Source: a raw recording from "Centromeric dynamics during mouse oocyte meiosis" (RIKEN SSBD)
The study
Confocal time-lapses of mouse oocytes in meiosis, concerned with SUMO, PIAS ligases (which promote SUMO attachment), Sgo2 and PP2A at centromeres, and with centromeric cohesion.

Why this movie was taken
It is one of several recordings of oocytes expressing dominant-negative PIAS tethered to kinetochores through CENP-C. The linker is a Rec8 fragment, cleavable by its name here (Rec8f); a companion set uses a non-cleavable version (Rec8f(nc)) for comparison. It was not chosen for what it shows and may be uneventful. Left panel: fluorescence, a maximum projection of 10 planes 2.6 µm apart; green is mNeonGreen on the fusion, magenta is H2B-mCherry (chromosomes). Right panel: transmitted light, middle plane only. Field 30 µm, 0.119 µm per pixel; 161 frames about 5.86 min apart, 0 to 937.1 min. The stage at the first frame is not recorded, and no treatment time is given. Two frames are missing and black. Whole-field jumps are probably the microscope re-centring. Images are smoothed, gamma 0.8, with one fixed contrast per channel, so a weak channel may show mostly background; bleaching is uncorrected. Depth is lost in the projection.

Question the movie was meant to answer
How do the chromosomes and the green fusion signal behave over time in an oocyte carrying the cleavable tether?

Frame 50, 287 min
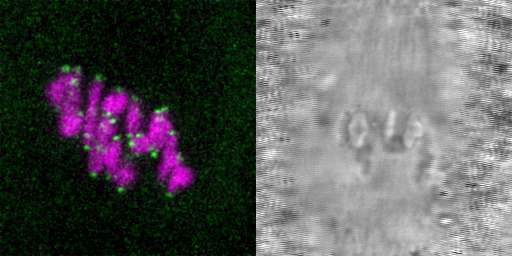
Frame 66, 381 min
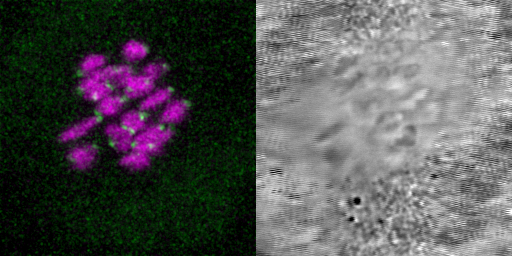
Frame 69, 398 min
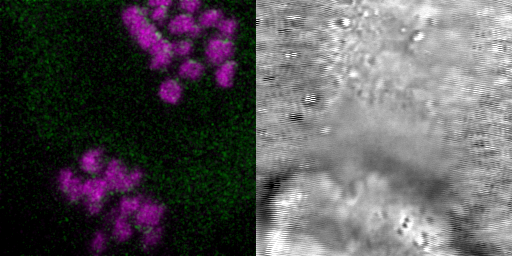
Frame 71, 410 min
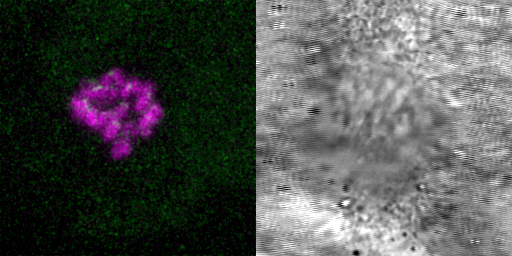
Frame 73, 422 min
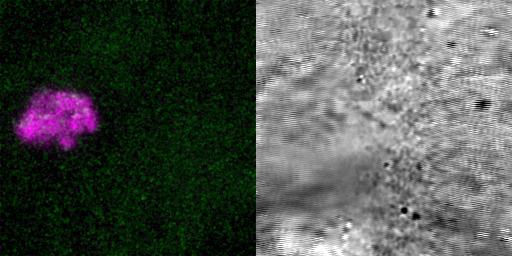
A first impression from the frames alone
Bivalent alignment worsens for about two hours, then homologues separate anyway. Seen: the band is best aligned near 240 min. From 264 min it becomes oblique, and the spread along the pulling axis grows from about 10-11 to 15 and then 19 µm. Bivalents are still scattered along the spindle at 381 min, yet two chromosome sets are about 20 µm apart at 398 min. Known: chromosomes normally tighten before anaphase I, although the mouse oocyte checkpoint tolerates a rare misaligned bivalent. Inference: kinetochore-microtubule attachments decay or are over-corrected while the checkpoint is already satisfied. Altered SUMO-dependent Sgo2/PP2A or Aurora B/C balance at kinetochores is one candidate cause. Oocytes with the non-cleavable tether can also divide without a compact plate, so cleavage is not needed, and no control without PIAS is available here. This is progressive loss of an alignment once gained, which differs from simple failure to congress.

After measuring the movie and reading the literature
A chromosome row loosens again before division
In one dividing mouse egg cell, paired chromosomes that had lined up become staggered again over about an hour and later separate without an obvious return to a tight row, but the flattened images cannot give their true depth or say why.

What cannot be tested comes first: depth is lost in the projection, no attachment or checkpoint marker is imaged, and there is no oocyte without the PIAS fragment. The projection alone could therefore produce part of what is described, and the cause is open.

In this one oocyte the bivalents form a band at about 230-275 min and then become staggered. Their extent along the pulling axis goes from 8-10 um to 14.4-15.6 um at 334-346 min, while the width across shrinks. The first reader was right that alignment loosens and that two sets are about 20 um apart at 398 min (20.3 um). The loosening does not continue to 19 um: it plateaus at 13-14.5 um, and the last value belongs to a frame in which homologues are already separating.

Is it tilt? Tilt towards the viewer certainly occurs in this dataset: L44 and L26 show end-on bivalents, and their projected spread rises as in the main movie. In the main movie, however, the axis swing and the rounding of bivalents come after the spread has peaked. A test of local bivalent shape that detects L44's end-on view finds no change during the main-movie rise (elongated share 0.54 to 0.56, round share 0.14 to 0.14). Rods remain long and in the plane, and mid-plane transmitted light shows chromosomes spread more widely, though noisily. Against this, the shape test also misses L44 at frames 55-58, shortly before its end-on view, so moderate tilt remains possible. By frames 64-67 the view is probably more inclined, and the egg set is nearly face-on after anaphase. Whether the stagger lasted until anaphase is thus not established.

I favour a real but moderate stagger of bivalents that still point the same way. The projected rise is seen in 3 of 5 other movies; it reverses in two, one of them (non-cleavable L18) without visible tilt and before anaphase. Reversal and preserved orientation give no support to failing attachments, but they do not exclude it, and a SUMO, Sgo2/PP2A or Aurora cause is untested.

The nearest paper opened already states that the first meiotic division tolerates rare misaligned bivalents; what would be new is loosening after a plate had formed. Another paper says the mouse meiosis I spindle does not rotate in metaphase, against both tilt and my reorientation idea. The source paper was not found. Original z-stacks and a tether-only control would decide.

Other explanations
A. Mainly projection of a tilting plate: about 28%. For: axis swings from about 110 to 142-155 deg, round bivalents at f66-67, nearly face-on egg set at f70-71 (11.3 x 10.1, 10.6 x 9.1 um), L44 and L26 as visible cases. Against: the swing and rounding start after the spread has peaked (f58-60); a check finds no rounding during the rise; rods are not shortened. A disc sum on the SDs of a check needs about 50 deg for the whole rise, about 30 deg for a little over half (inference).
B. Attachments decay or are over-corrected while the checkpoint is satisfied (first reader): about 14%. For: alignment does loosen. Against: plateau, bivalents stay elongated and co-oriented, mutL18 recovers. Never imaged.
C. A PIAS/SUMO, Sgo2/PP2A or Aurora cause: untestable here, not separately weighted.
D. Threshold, bleaching, saturation or frame-splicing artefact: about 3%. Against: stable mask area, no saturation, no black frames.

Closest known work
Nearest: PMC3898714 (opened, passages): meiosis I is unaffected by rare misaligned bivalents, and the checkpoint response to a few is weak. Its reference list gives titles of 2012 papers saying APC timing is not predicted by bivalent alignment and signalling is uncoupled from position (not opened). Same: anaphase without full alignment. Left as new: loosening after a plate had formed, here in oocytes with tethered PIAS(dn).
PMC11496499 (opened, passages): Aurora-B SUMO-site mutants misalign chromosomes in mouse MI oocytes; controls are already 35-40% misaligned. Differs: static images, no gain then loss.
PMC6063951 (opened, passages): MI spindle moves to the cortex from about 6 h after nuclear breakdown; here the rise starts earlier (about 4.7 h), the swing at about 6 h.
PMC8077531 (opened, passages): MI spindle migrates straight and does not rotate or oscillate in metaphase, which counts against A and against spindle reorientation as the cause.
PMC5222697 (abstract only): PIAS/SUMO in C. elegans congression; different organism.

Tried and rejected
My first draft made tilt the main cause and called the finding an artefact; the extra test and the timing went against that, so it was withdrawn. The draft also used mutL18 as support for tilt, which its in-plane rods do not allow. Second-moment rod length barely fell in L44 despite visible tilt, so it was not used. Autocorrelation length falls 5.1 -> 3.3 um in the main movie but starts inflated by touching bivalents; its along/across ratio is 1.44, then 1.65 at f57-59, then 1.24 at f66-67, and is as high as 1.60 in L44 at f55-58, so it cannot exclude moderate tilt. Absolute transmitted-light spread also rises in L44, L26 and mutL18. L26 axis-based extents are unreliable (coherence about 0.1); cloud minor axis used there. Last search refused.

